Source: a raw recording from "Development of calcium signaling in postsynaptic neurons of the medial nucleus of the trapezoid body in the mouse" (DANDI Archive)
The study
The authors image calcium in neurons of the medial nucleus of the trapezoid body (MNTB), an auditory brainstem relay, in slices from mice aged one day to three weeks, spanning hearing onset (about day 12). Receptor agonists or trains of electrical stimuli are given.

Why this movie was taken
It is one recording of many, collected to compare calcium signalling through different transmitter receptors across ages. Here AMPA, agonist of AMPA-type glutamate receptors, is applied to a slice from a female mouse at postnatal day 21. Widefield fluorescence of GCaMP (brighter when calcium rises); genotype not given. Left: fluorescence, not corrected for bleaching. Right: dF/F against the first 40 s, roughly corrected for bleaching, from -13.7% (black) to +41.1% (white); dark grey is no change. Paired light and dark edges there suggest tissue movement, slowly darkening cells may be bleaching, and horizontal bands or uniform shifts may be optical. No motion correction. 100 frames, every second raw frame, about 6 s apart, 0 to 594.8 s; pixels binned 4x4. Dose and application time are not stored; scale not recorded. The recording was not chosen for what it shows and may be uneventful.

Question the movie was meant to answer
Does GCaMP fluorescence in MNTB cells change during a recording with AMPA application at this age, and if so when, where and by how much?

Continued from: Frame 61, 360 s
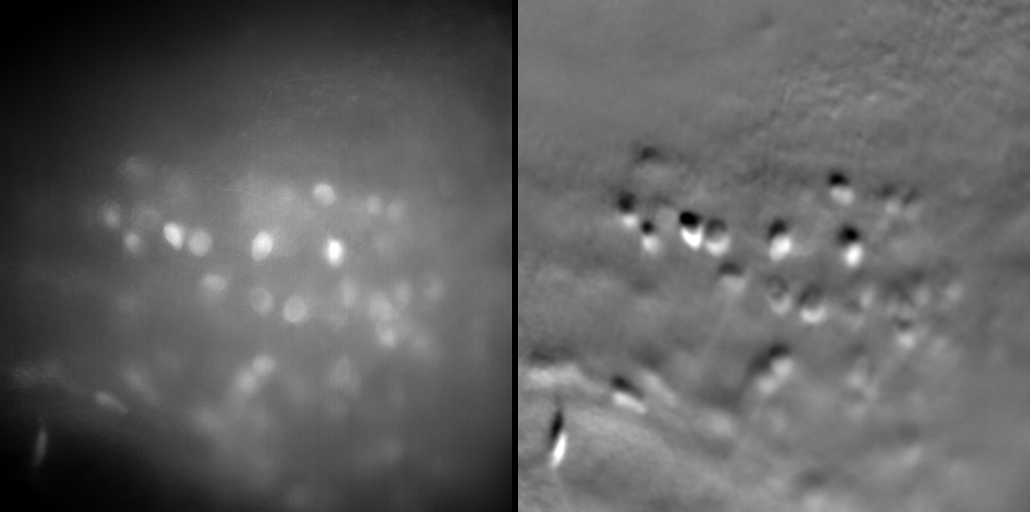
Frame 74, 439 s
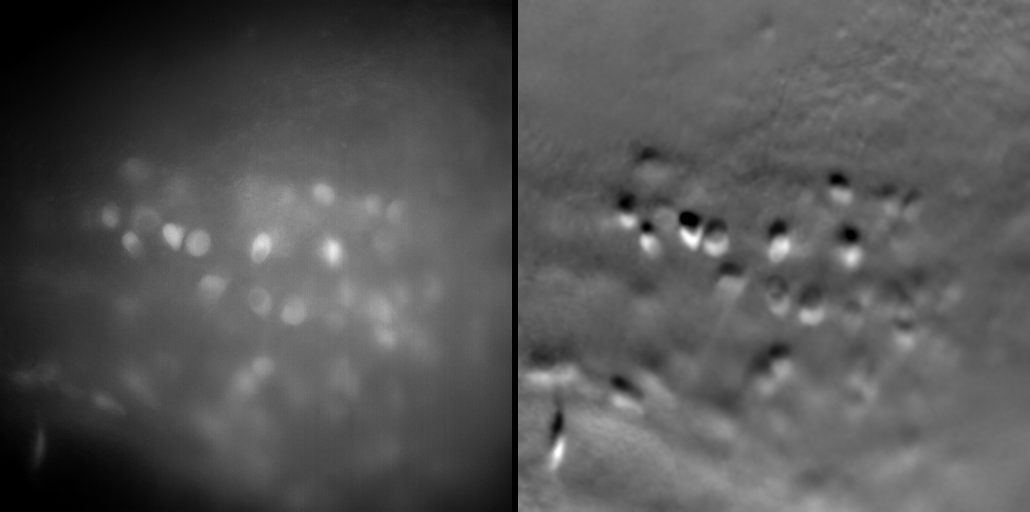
The principal neurons show no new calcium response from 360 to 439 s: no soma brightens on its own, and their brightness ranking holds. The small somata in the cluster farthest along the nucleus look, if anything, fainter and more blurred, which could be further recovery or loss of focus.

Focus is the better-supported change. Several somata near the brightest pair gain crisper outlines while others soften, and the neurons also shift slightly sideways, so the slice has probably tilted or moved in depth. The faint soma beside the brightest cells now has a clearer edge against darker surroundings. This is not good evidence for renewed or residual calcium, because a cell coming into focus would look the same.

One soma below that pair shows a thin, straight streak extending toward the slice margin, perhaps its dendrite or axon. It becomes somewhat clearer without a signal travelling along it, so focus or displacement is likelier than calcium entry. Any remaining AMPA-driven entry must be small, or balanced by extrusion.

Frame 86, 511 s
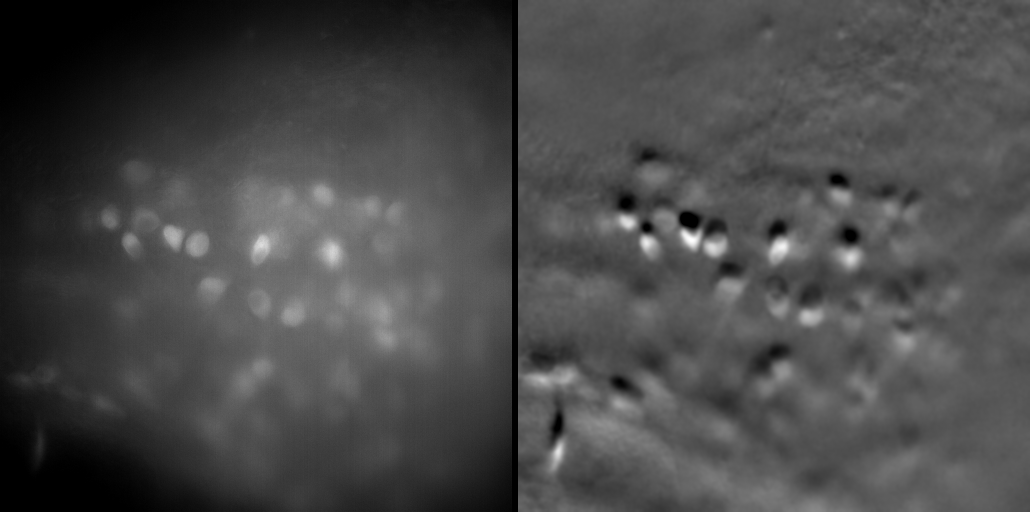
The principal neurons show no new calcium response from 439 to 511 s. No soma rises abruptly, and none of the small brightness changes is shared by the cells that responded at 174–186 s. A synchronous rise of that size should be visible; brief single spikes could still be missed. The neurons are probably back near rest, or held at a small offset by weak residual entry, which focus change prevents me from measuring.

Focus keeps creeping. Several bright somata and the far cluster soften and lose contrast, while the faint soma beside the brightest cells gains about a quarter as its outline becomes ring-like. A gain this gradual, with a sharpening edge while others blur, fits a cell coming into focus rather than renewed calcium entry. The slice still drifts toward its margin, at about half its earlier pace.

The thin streak from the soma below the brightest pair persists, and a similar one lies near the far cluster. Neither carries a travelling signal, so both fit neurites seen through displacement or focus. The darkening at 511 s spans cells, neuropil and empty margin alike, so bleaching or an optical change is likelier than calcium recovery.

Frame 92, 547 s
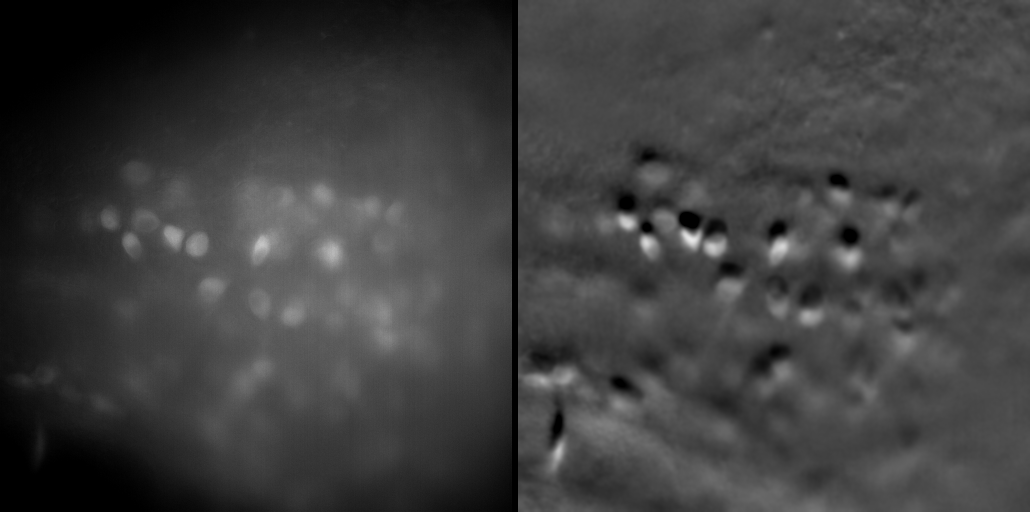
The principal neurons show no new calcium response from 511 to 547 s. No soma fills abruptly, and the slice hardly moves sideways. The far cluster and several bright somata nevertheless fade by about a tenth to a third against their surroundings, blurring as they do so, while the faint soma beside the brightest cells holds or gains slightly. Opposite changes in different cells fit continuing focus change better than a shared fall in calcium. The whole field also lightens and darkens between frames, ending darker at 547 s in cells and cell-poor tissue alike, so bleaching or optical fading is likely.

About six minutes after onset, no soma shows the delayed, sustained calcium rise, obvious swelling or sudden loss of GCaMP that might suggest calcium overload or membrane rupture. The agonist-evoked load was therefore probably within what pumps, exchangers and mitochondria could handle, although slow or modest damage would escape this view. Washout and continued AMPA with strongly desensitised receptors would look equally quiet. The thin streaks near two somata persist without a travelling signal, so they still fit neurites revealed by displacement or focus.

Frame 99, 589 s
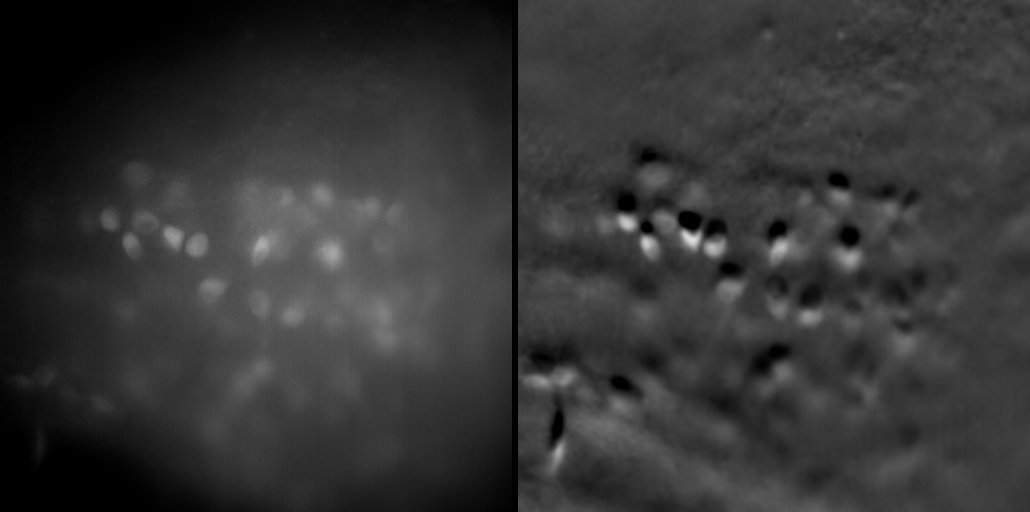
The principal neurons near the end of the recording without a further calcium response: from 547 to 589 s no soma rises. Several bright somata and the far cluster keep losing contrast, by about 10 to 25%, while the faint soma beside the brightest cells stays crisp and level. This again fits defocus and bleaching rather than a shared calcium swing. The slice creeps a little further toward its margin. The field lightens until about 559 s and then darkens across cells and tissue together, so this is probably optical.

Across the movie, the one convincing event remains the rise at 174–186 s, staggered by up to about 12 s between cells. Early responders recovered within roughly a minute, whereas others declined over minutes. That pattern fits AMPA-driven depolarisation and calcium entry, then desensitisation, washout or both, with differences in depth, receptors or extrusion setting the pace. Without the application time or a vehicle control, AMPA as the trigger is an inference, though similar timing in the dataset's other AMPA recordings supports it.

The faint soma now stands out from its surroundings about as strongly as at the peak of the response, but its sharpened outline shows that this comes from focus. It is no evidence of residual calcium, and full recovery remains unmeasured.

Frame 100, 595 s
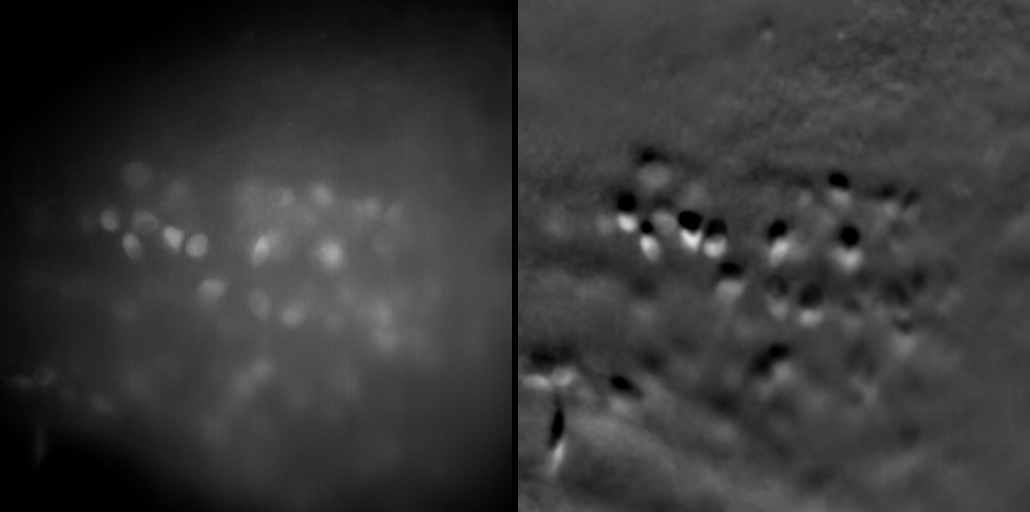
The principal neurons show no calcium change in the final 6 s. Every soma keeps its brightness rank, and the paired rims on somata and slender marginal profiles match those at 589 s, so the slice remains displaced from its starting position, by more than half a soma diameter. A slight lightening of the upper field spans cells and cell-poor tissue together and is no larger than earlier flicker, so it is probably optical.

The steady state means that any remaining calcium entry is closely matched by extrusion, but it does not show that the neurons have returned to their starting calcium. The faint soma beside the brightest cells still looks lighter than its surroundings because it is now in better focus. Washout and desensitised receptors with AMPA still present remain indistinguishable.

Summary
MNTB principal neurons normally turn calyx-driven glutamate input into precisely timed inhibition. Applied AMPA bypasses the calyx: receptor current should depolarise the soma and open voltage-gated calcium channels. Receptors at this synapse are also reported to be calcium-permeable, with GluA1 giving way to GluA4 and little GluA2 (PMC6961283), so direct entry is likely too. Potassium conductances, buffers and extrusion limit the rise.

Here the neurons showed no detectable response from 0 to 168 s, while the slice drifted steadily toward its margin. Calcium then rose in two or three bright somata by 174 s, in most others at 180 s and in some blurred ones at 186 s. The tissue between cells brightened more slowly, to about 8% near 204 s. Recovery differed: some early responders lost about half their rise by 204 s and were near their starting level by 270 s, while many crisp somata declined over minutes and several blurred ones stayed high to 354 s. At 360 s the whole field jumped by about 7% as the slice jerked backward, probably an optical or mechanical disturbance. Focus then changed, so later recovery cannot be judged. No second response, obvious swelling or sudden GCaMP loss was seen.

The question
Answered for this slice: yes, GCaMP fluorescence rises, beginning at 174–186 s, in about 22 of 26 somata that could be followed through the drift. Their brightness over local surroundings grows by roughly 15 to 70%, typically about 50%; this is about 9 to 17% of total light at the soma, haze included. The very brightest cells reach the display ceiling, so their values are minimum estimates. At least three somata, two near the nucleus's edge, do not respond. Surrounding tissue and a slender marginal profile brighten too, but neuropil, glia and deep cells cannot be separated.

The dataset's other AMPA recordings at P14 and P21 first brighten at about 145 to 170 s, and an NMDA recording from this animal does not, which supports AMPA as the trigger. Without the application time or a vehicle control, it remains an inference. Large values at cell edges in dF/F are displacement.

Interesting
First, cells recovered at very different speeds, and some early responders recovered fastest. Desensitisation, drug leaving superficial cells first, or stronger extrusion could explain this. I am fairly sure of the difference, unsure of its cause, because slower cells also look deeper. Timed washout, cyclothiazide to block desensitisation, and recordings at known depth would separate these.

Second, a few somata stayed silent among responders. They may have little receptor, poor health or weak indicator. Confidence in the silence is moderate, in any cause low. Repeated applications, high potassium to test viability, and NASPM to block calcium-permeable AMPA receptors would help.

Third, the tissue stretched slightly, by about 1% between somata along the drift by 354 s, faster after the response began. AMPA-driven swelling is possible, but the stretch was in one direction, so tilt or lifting of the slice is at least as likely. Confidence is low; a vehicle control with depth tracking would test it.

